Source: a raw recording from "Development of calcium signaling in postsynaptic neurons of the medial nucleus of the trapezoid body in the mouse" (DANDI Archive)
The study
The medial nucleus of the trapezoid body (MNTB) is an auditory brainstem relay of glycinergic neurons, each driven by a giant glutamatergic synapse, the calyx of Held. The authors imaged calcium in slices from mice aged one day to three weeks, spanning hearing onset (about day 12), during transmitter receptor agonists or trains of electrical stimuli.

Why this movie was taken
It is one of many recordings collected to compare calcium signalling through different receptors across ages; it was not picked for what it shows and may be uneventful. Here AMPA, an agonist of AMPA-type glutamate receptors, was applied to a slice from a female mouse at postnatal day 21. Times and doses are not stored. Widefield GCaMP fluorescence (brighter when calcium rises). Left: fluorescence, fixed contrast, not bleach-corrected. Right: dF/F against the first 40 s, with a rough regional linear bleaching correction (black -4.5%, dark grey none, white +13.6%); slow darkening of cells there may be bleaching, paired light and dark edges movement, and bands or uniform shifts optical. No motion correction. Every second raw frame, binned 4x4; 100 frames, about 6 s apart, 0 to 594.4 s. Scale not recorded; orientation may be rotated or mirrored.

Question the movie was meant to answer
Does calcium in MNTB cells change when AMPA is applied at this age, and if so when and in which cells?

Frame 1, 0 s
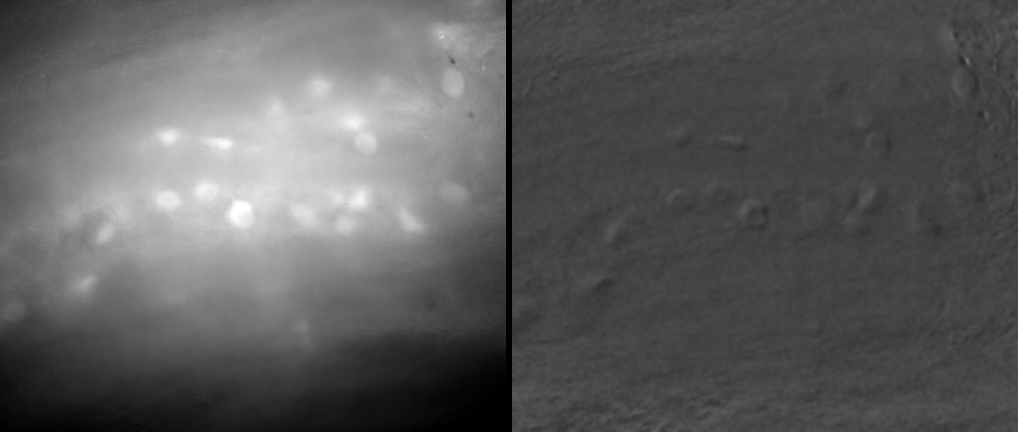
The slice holds MNTB principal neurons, glycinergic relay cells that turn excitation from the cochlear nucleus into precisely timed inhibition of other auditory brainstem nuclei. Each is normally driven by one calyx of Held, whose glutamate opens fast AMPA receptors on the soma. Bath AMPA bypasses the calyx and acts on those receptors directly. Calcium could then enter through calcium-permeable AMPA receptors, which other work finds in these neurons, and through voltage-gated channels opened by depolarisation. Pumps, exchangers, mitochondria and binding proteins such as parvalbumin would oppose the rise. At P21, well after hearing onset, strong potassium conductances, receptor desensitisation and mature buffering probably limit it, so a small response or none is plausible.

At present the cells appear to be at rest. About twenty rounded or elongated GCaMP-positive somata, probably mostly principal neurons, lie in loose rows within a diffuse glow of out-of-focus cells and neuropil. Their unequal brightness cannot rank their calcium, because expression and depth also differ; the brightest cell could be calcium-loaded or simply express more sensor. dF/F sits near zero, and the paired edges on somata indicate slight tissue displacement relative to the baseline average rather than calcium change. No cell shows a whole-soma rise.

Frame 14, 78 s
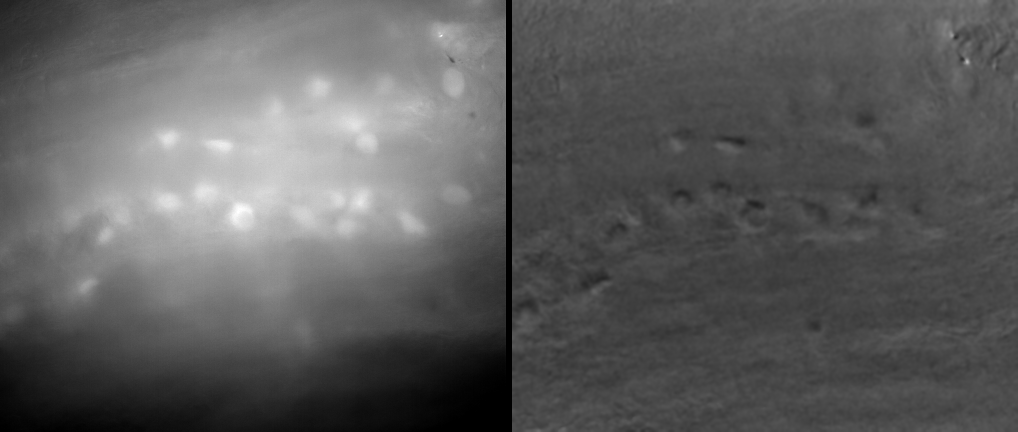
The MNTB neurons show no clear calcium rise yet. From about 36 to 66 s several somata dim gradually, a few of them more than the surrounding neuropil, most plainly one in the upper row and a close pair in the lower row. Bleaching of GCaMP or a slow focus drift explains this more simply than falling calcium, since resting neurons have little calcium left to lose.

Between 66 and 78 s the tissue shifts abruptly: many somata gain a dark edge on one side and a bright edge on the opposite side, and some look softer, so the slice probably moved sideways and slightly in depth. The diffuse signal also lifts across nearly the whole field, including regions without visible somata. An early AMPA-driven rise in neuropil or out-of-focus cells is possible, but its coincidence with the movement favours an optical cause. A solution change could have disturbed the slice, though that is a guess. Whole-soma brightening that outlasts the shift would be the evidence for AMPA receptor activation.

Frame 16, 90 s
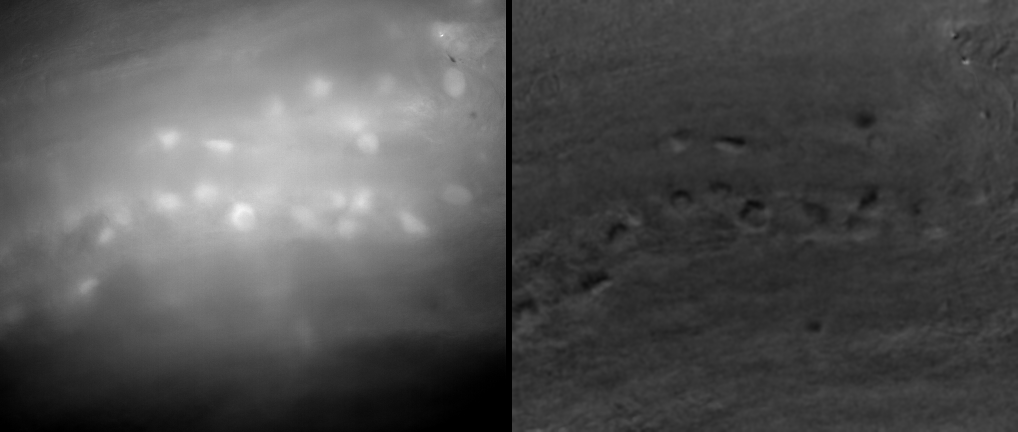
The MNTB neurons still show no calcium rise that could be assigned to AMPA receptors. The field-wide lift seen by 78 s reverses over the next 12 s: dF/F sinks steadily back to about baseline across the nucleus and the surrounding tissue alike, without any soma brightening as a whole. A brief response in neuropil or out-of-focus cells cannot be excluded, but calcium entering through receptors on the principal neurons should stand out in the somata, so the reversal strengthens the optical reading.

Several somata instead grow darker than their surroundings, chiefly one in the upper row and the close group in the lower row. Others keep one-sided dark rims with a faint bright opposite edge, so the tissue has not returned to its baseline position. Bleaching, added to this displacement and probably some defocus, accounts for the dimming better than calcium extrusion from resting cells. Agonist may not have arrived yet, or these mature neurons may be containing its effect; the frames cannot separate the two.

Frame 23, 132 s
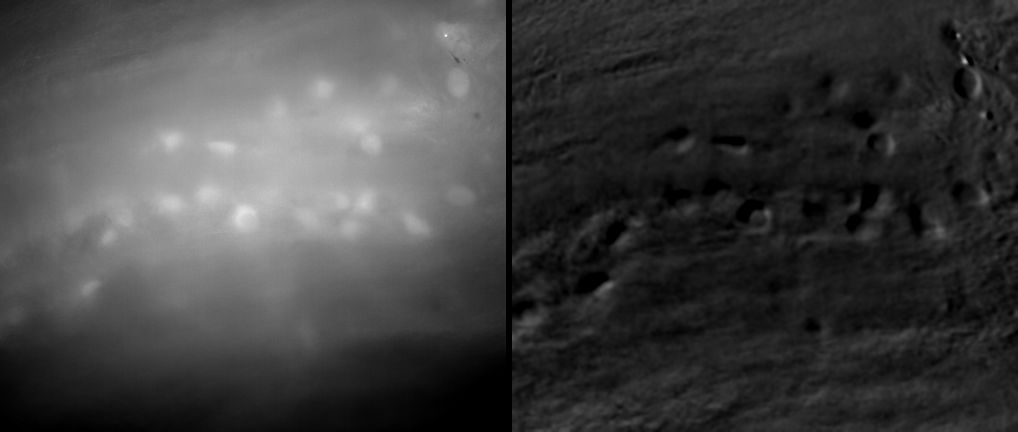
The MNTB neurons still show no AMPA-driven calcium rise; the slice moves again instead. From 90 to 108 s, fastest between 96 and 102 s, somata across the nucleus, including the large oval cell near the tissue edge, glide the same way and gain a dark rim on one side and a bright rim on the other. The bright crescents are therefore displaced cell borders, not calcium entering one side of a soma. The cells keep creeping to 132 s, when they lie about a sixth of a soma width from where they began. Their spacing has also widened by about 1%, so the tissue is deforming slightly as well as sliding. AMPA-induced swelling could do that, but the widening was already measurable in the first minute, when calcium was quiet, so slow relaxation of the slice, drift or tilt fits better.

Meanwhile fluorescence sinks below baseline in somata and surrounding tissue alike, and several lower-row cells darken most. Bleaching plus defocus probably explains this; acidification during strong depolarisation can also dim GCaMP, but nothing here shows that depolarisation. A small calcium rise could be hidden beneath this decline, whereas a large, sustained somatic one should still be visible.

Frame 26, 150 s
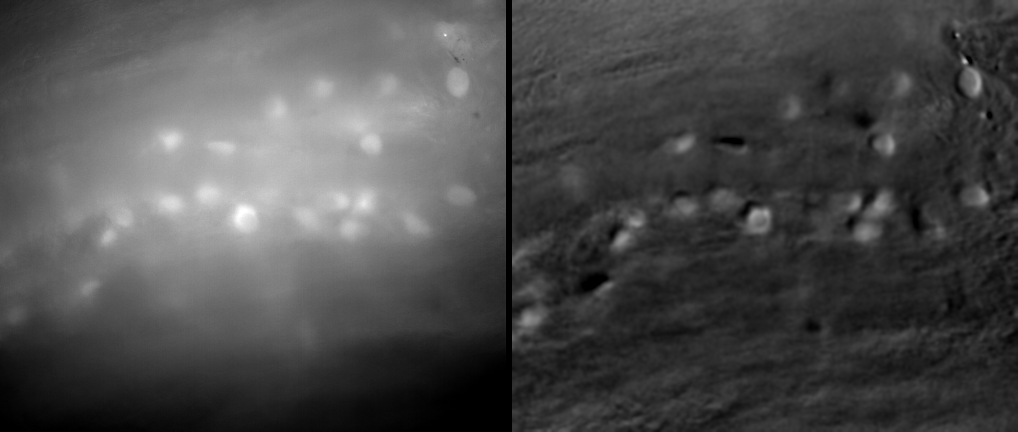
The MNTB neurons now respond: between 144 and 150 s, calcium rises in many somata at once, probably because AMPA has reached its receptors. Whole cell bodies brighten in both rows, including the large oval cell near the tissue edge, and two previously faint upper-row cells now stand out. The old displacement rims stay in place, so a new slide of the slice does not explain this. Depolarisation opening voltage-gated calcium channels, with or without entry through calcium-permeable AMPA receptors, would produce such a near-synchronous rise; GCaMP cannot separate these routes.

The response is selective. The flat, elongated upper-row cell, a dark cell at the lower end of the lower row and one near its opposite end show little or none. They may be better buffered, unhealthy, shifted out of focus or not principal neurons. The surrounding glow also lifts, probably from out-of-focus cells and neuropil, although an optical contribution remains possible. With only one frame of elevation, its duration is still unknown.

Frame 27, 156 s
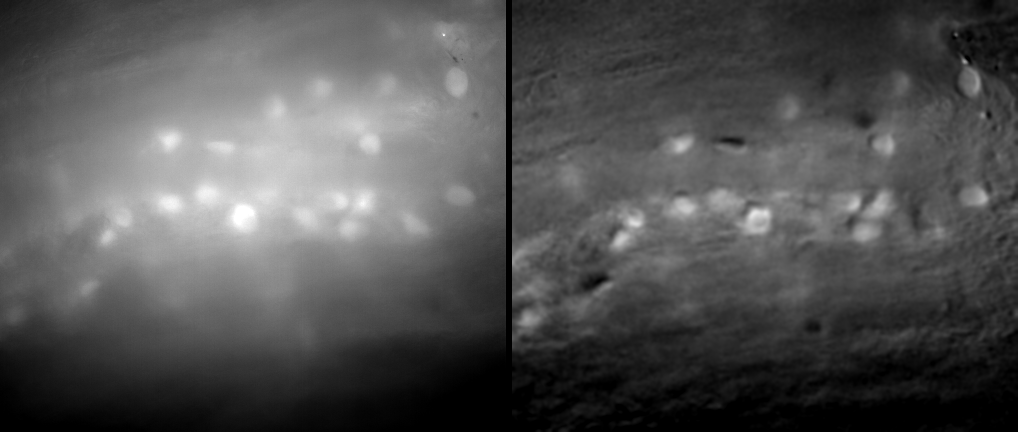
The MNTB neurons hold their calcium elevated for a second frame, so the somatic rise is more than single-frame flicker. Several lower-row cells stand out a little further from their surroundings, and the large oval cell near the tissue edge holds its elevation against its own surroundings. Continued AMPA receptor drive probably keeps entry ahead of buffering and extrusion in most responders.

The larger change is now between the cells: within 6 s the diffuse glow around and between the two rows strengthens by about 5%, roughly twice the previous step. That fits recruitment of out-of-focus neurons, dendrites and neuropil, though light scattered from responding somata must contribute. The simultaneous darkening at the margins is a separate matter: the same horizontal bands darkened the margins at 18, 30, 42 and 48 s, before any calcium change, and they spare the middle of the field where the glow rises. Because part of each soma's gain comes from this rising background, the extra somatic increase is uncertain. The flat upper-row cell and the dark lower-row cell still show no strong whole-soma rise.

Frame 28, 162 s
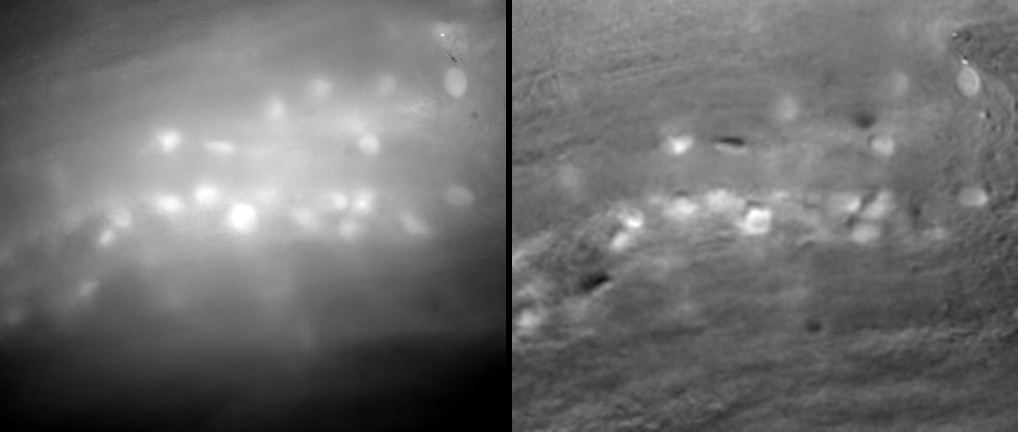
The responding MNTB neurons keep their calcium elevated for a third frame, about 12 s after the rise was first seen. The brightest lower-row cell, its neighbours and the close pair further along that row stay bright as whole somata. A plateau like this suggests that AMPA receptor drive and any voltage-gated entry still roughly balance buffering and extrusion. The lower-row cluster nearer the tissue edge stands out marginally less, but the rising background makes a true calcium decline uncertain.

The tissue margins, darkened at 156 s, return within one frame, as the earlier horizontal bands did, so their darkening carried no calcium information. The glow between the rows behaves differently: it keeps climbing, by a further 2-3%, where the bands did not reach. Since the somata had nearly reached their plateau by 150-156 s, this diffuse signal lags them by a frame or two, probably because deeper, out-of-focus cells, dendrites or neuropil load later; scattered light or a focus shift could add to it. The flat upper-row cell and dark lower-row cell gain barely more than that glow, supporting differences between cells.

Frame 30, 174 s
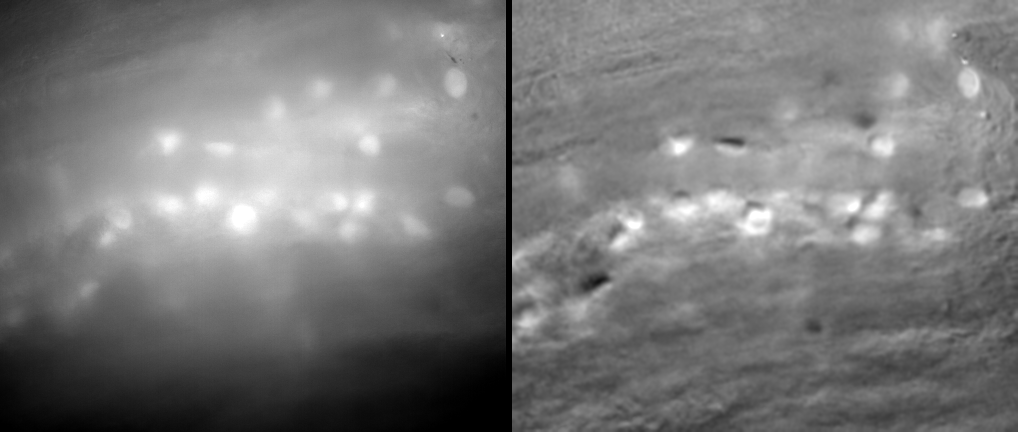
The MNTB neurons stay in the calcium-elevated state, about 24 s after the rise began, but their time courses now diverge along the nucleus. Nearer the tissue edge, the large oval cell, the lower-row cluster, the rounded upper-row cell above it and a fainter soma further out gain on their surroundings at 168 s and hold that level at 174 s; much of the continuing increase there is the shared background. The cluster's weaker contrast at 162 s was therefore not the start of recovery. Entry probably still matches or exceeds buffering and extrusion in these cells.

Meanwhile the cells away from that edge have passed their crest: a faint upper-row soma nearer the middle fades, the close pair at the far end of the lower row weakens, and so do several somata of the lower row between them. Agonist reaching or leaving the two sides at different times, receptor desensitisation or calcium clearance could explain this ordered split, although a small focus tilt across the slice could mimic it. A hazy patch also appears beside the upper tissue edge at 174 s, perhaps deeper cells responding late, but one frame cannot establish that. The flat upper-row and dark lower-row cells still show no comparable rise.

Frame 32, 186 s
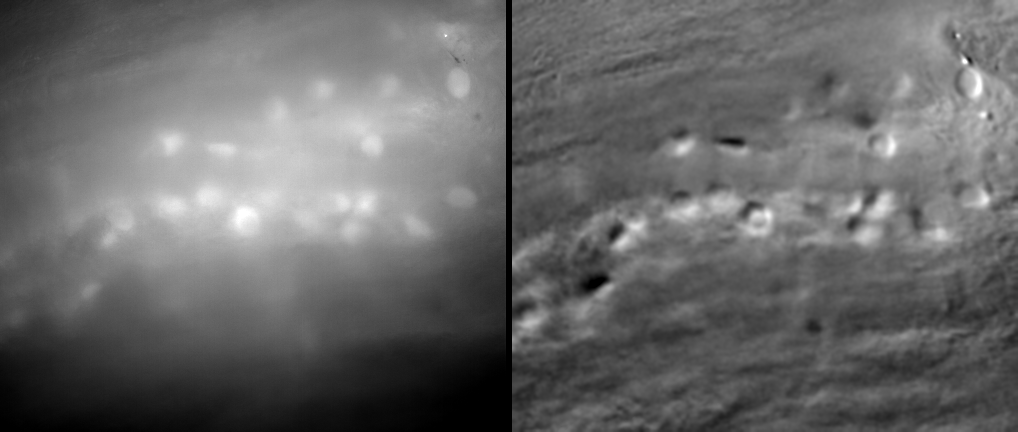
The MNTB neurons begin to lose their elevated calcium, roughly 36 s after the rise was first seen. Whole-soma signal falls over both 6 s steps in the large oval cell, the rounded upper-row cells and the lower-row cluster nearer the tissue edge, which had held its peak until 174 s. Pumps, exchangers and mitochondria now probably remove calcium faster than it enters, because AMPA is washing out, receptors are desensitising or calcium channels are inactivating; the frames cannot separate these.

The slice also slides again, by about a tenth of a soma width, adding dark rims on one side of many somata and bright rims opposite. Displacement alone should spare cell centres, yet the oval cell's interior loses about a third of its excess over the surroundings, supporting a real decline, although defocus and the falling background could contribute. Recovery is incomplete: by 186 s most responders still keep roughly 40-60% of their excess. The hazy patch by the upper tissue edge largely fades, so a sustained late response in deeper cells there is unlikely.

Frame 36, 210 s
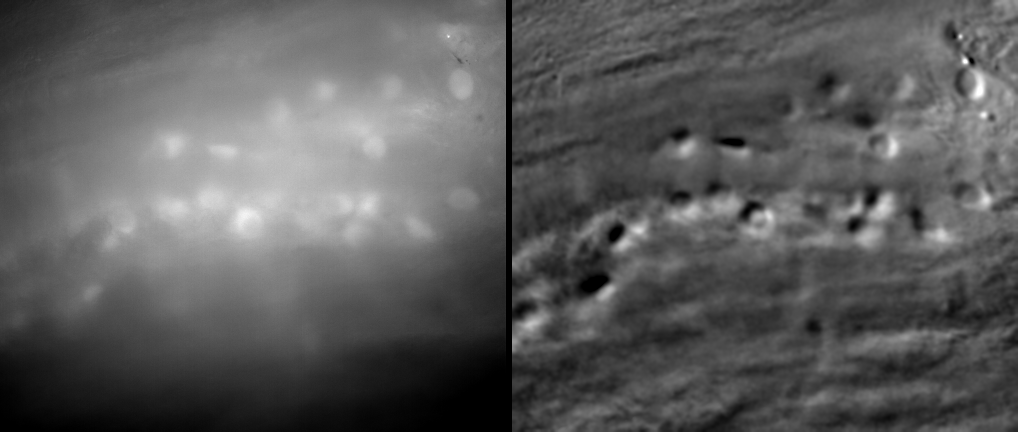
The MNTB neurons continue to lose calcium, gradually rather than in another step. By 210 s, about a minute after the rise began, most responders stand out from their surroundings about as much as they did before it; the large oval cell and the lower-row cluster nearer the tissue edge lag slightly. Onset took about one frame, but this decline spans at least four, as expected if clearance only slowly outpaces residual entry while AMPA washes out or receptors desensitise. Bleaching and the falling background glow probably exaggerate it.

The slice also keeps creeping in the same direction, deepening the dark rims, so the bright lower-row flanks no longer prove that calcium remains high there.

The flat upper-row cell and the dark lower-row cell now lie just beside their dark patches, which mark where they used to be. Seen at their new positions, both cells are still there, and neither shared the step its neighbours made: at onset their contrast with the tissue barely changed, and later it gained at most about two points. Their receptors, buffering or health may differ, or they may not be principal neurons; displacement alone does not explain them.

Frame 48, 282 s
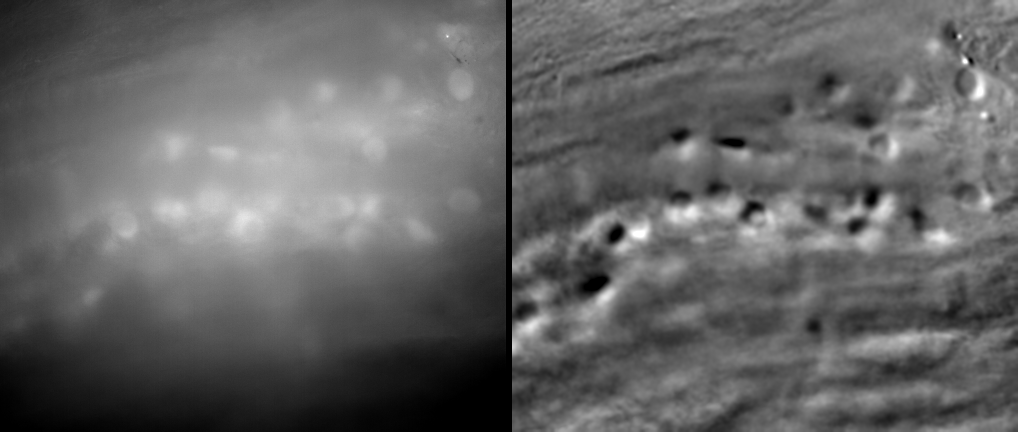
Most MNTB neurons finish losing their AMPA-evoked calcium, while one lower-row neuron goes the other way. From 210 to about 246 s, the brightest lower-row soma and the rounded upper-row cells nearer the tissue edge keep fading, and the large oval cell sinks to about its pre-rise contrast with the tissue. Clearance probably still exceeds residual entry.

From the start of this interval, the neuron beside the dark patch toward the far end of the lower row brightens again over successive frames, peaks near 264 s and stands out as a distinct whole soma at 282 s; a neighbour further along looks brighter more weakly. The dark patches cannot show whether the tissue moved, since they mark where cells sat during the first 40 s. The somata themselves show that it did, this cell by nearly a fifth of a soma width, which carries it further off its old footprint and raises its dF/F. Slow calcium loading in a cell with weak extrusion is possible, but the neuron also gains a broader, crisper outline while the brightest soma blurs, so its coming into focus probably produces much of the contrast. The field-wide lift after 246 s likewise favours an optical contribution over a second AMPA response. A small spot emerging near the upper tissue edge remains unexplained.

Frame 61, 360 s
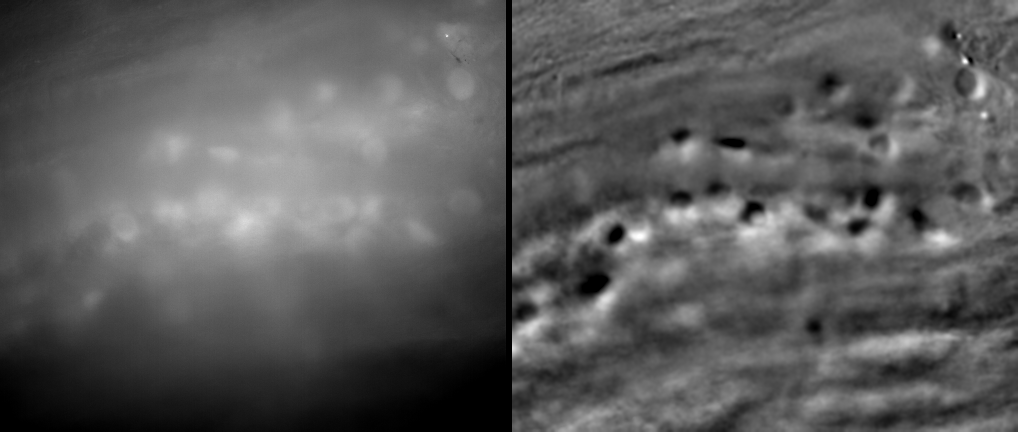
The MNTB neurons show no second calcium rise; they appear to have returned to near rest, about two to three and a half minutes after the AMPA response began. No soma brightens as a whole, and nearly all responders, including the large oval cell, now stand out from the tissue less than before the response. That is consistent with clearance having caught up with entry, although bleaching and blur also lower the contrast.

The neuron that had brightened toward the far end of the lower row gradually weakens and flattens by 360 s. Slow extrusion of a late calcium load could do this, but lower-row somata soften generally and their signal spreads into haze below and between them, so gradual defocus explains both better. Dark patches in that row also deepen where somata used to lie, as the cells creep and spread a little further without an abrupt slide; cell spacing is now about 2-4% wider than at the start. Whether individual cells have recovered fully therefore cannot be read from their contrast alone. The small spot near the upper tissue edge persists almost unchanged, which argues against a transient calcium signal there.

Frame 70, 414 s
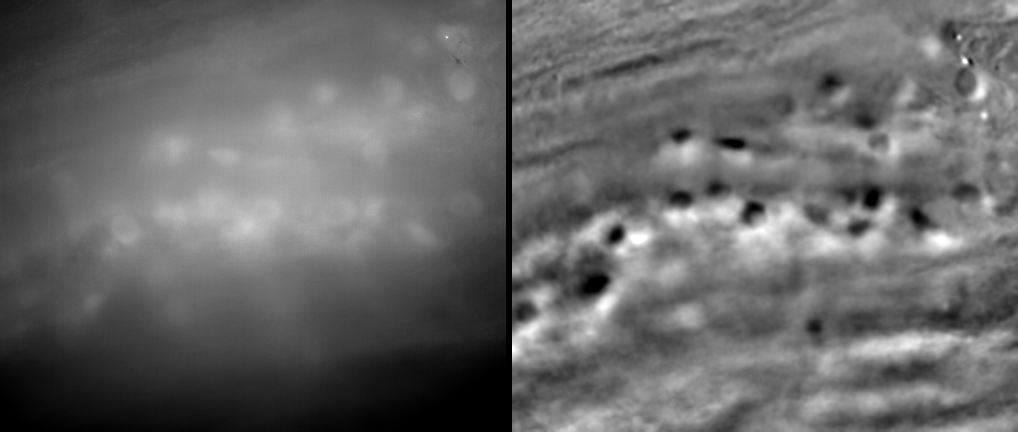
The MNTB neurons remain near rest, with no new AMPA-driven calcium rise some three and a half to four and a half minutes after the response began. Between 360 and 408 s the somata change little: the large oval cell and the rounded upper-row cells do not brighten as whole bodies. Calcium entry and clearance therefore appear balanced at a low level, although a small residual load could be hidden by bleaching.

At 414 s dF/F lifts slightly across the field, but just as much in tissue without visible somata as in the cell rows. The tissue jerks in the same frame, by about a twentieth of a soma width. AMPA receptors on principal neurons should favour the somata, so a small mechanical and focus change explains the lift better. The brightest lower-row soma and the flat upper-row cell also lose a little contrast, probably through bleaching and continued slow defocus. The slice has not stopped moving: its cells shift by about a tenth of a soma width across this interval, which the dark patches, being imprints of their starting positions, cannot show.

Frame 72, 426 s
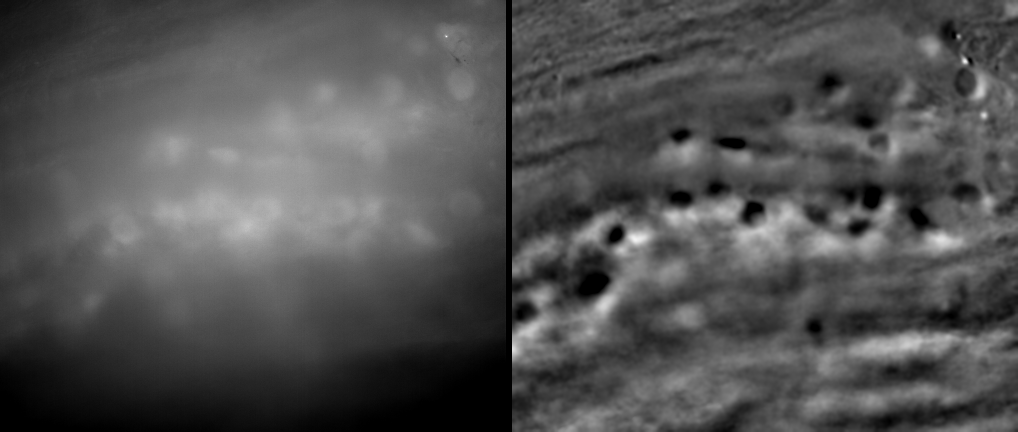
The MNTB neurons stay near rest, with no new AMPA-evoked calcium rise. The slight field-wide lift seen at 414 s reverses over the next two frames, and dF/F falls in the somata, in the tissue between the rows and in regions without visible cells alike. The large oval cell's interior and the rounded upper-row somata sink roughly in step with their surroundings. Calcium extrusion from principal neurons should lower their somata more than cell-free tissue, so this shared fall is probably a change in illumination or focus, and it supports the optical reading of the earlier lift.

The somata slip back only slightly after the jerk at 414 s, by less than they had just moved, so lateral displacement cannot account for so broad a fall. Any slow clearance of a small residual calcium load would be lost within this shift. The frames therefore add nothing about how completely individual neurons have recovered.

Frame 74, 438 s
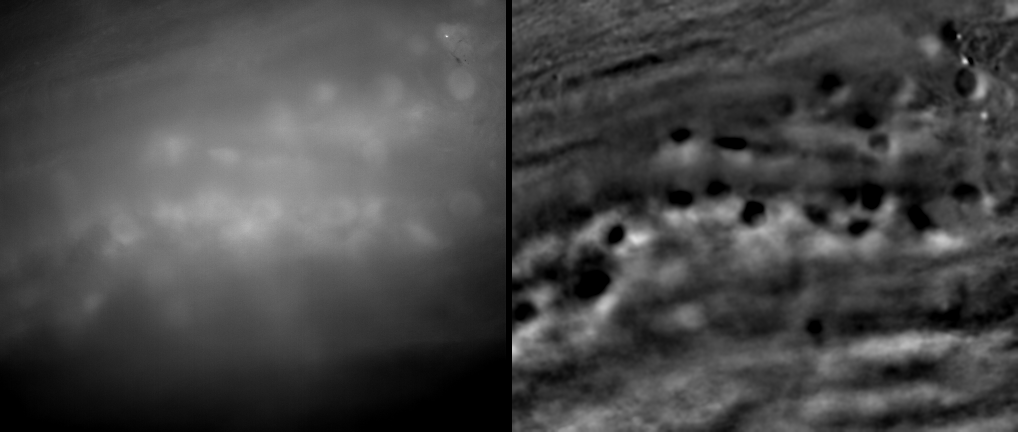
The MNTB neurons still show no new calcium rise, and nothing here separates further calcium clearance from a shared loss of signal. dF/F keeps sinking over both 6 s steps, so the fall that followed the 414 s lift has now run for about four frames. It affects the large oval cell's interior, the rounded upper-row somata, the glow between the rows and tissue without visible cells. Pumps and exchangers emptying the principal neurons should act mainly on their somata, so a drift in illumination or focus, with some bleaching, remains the likelier cause.

The dark patches seem to grow, but the somata themselves hardly move, so the general darkening probably widens these imprints of their old positions without a new slide or cell swelling. The neurons probably still hold calcium near rest, though a falling baseline could conceal a small residual load.

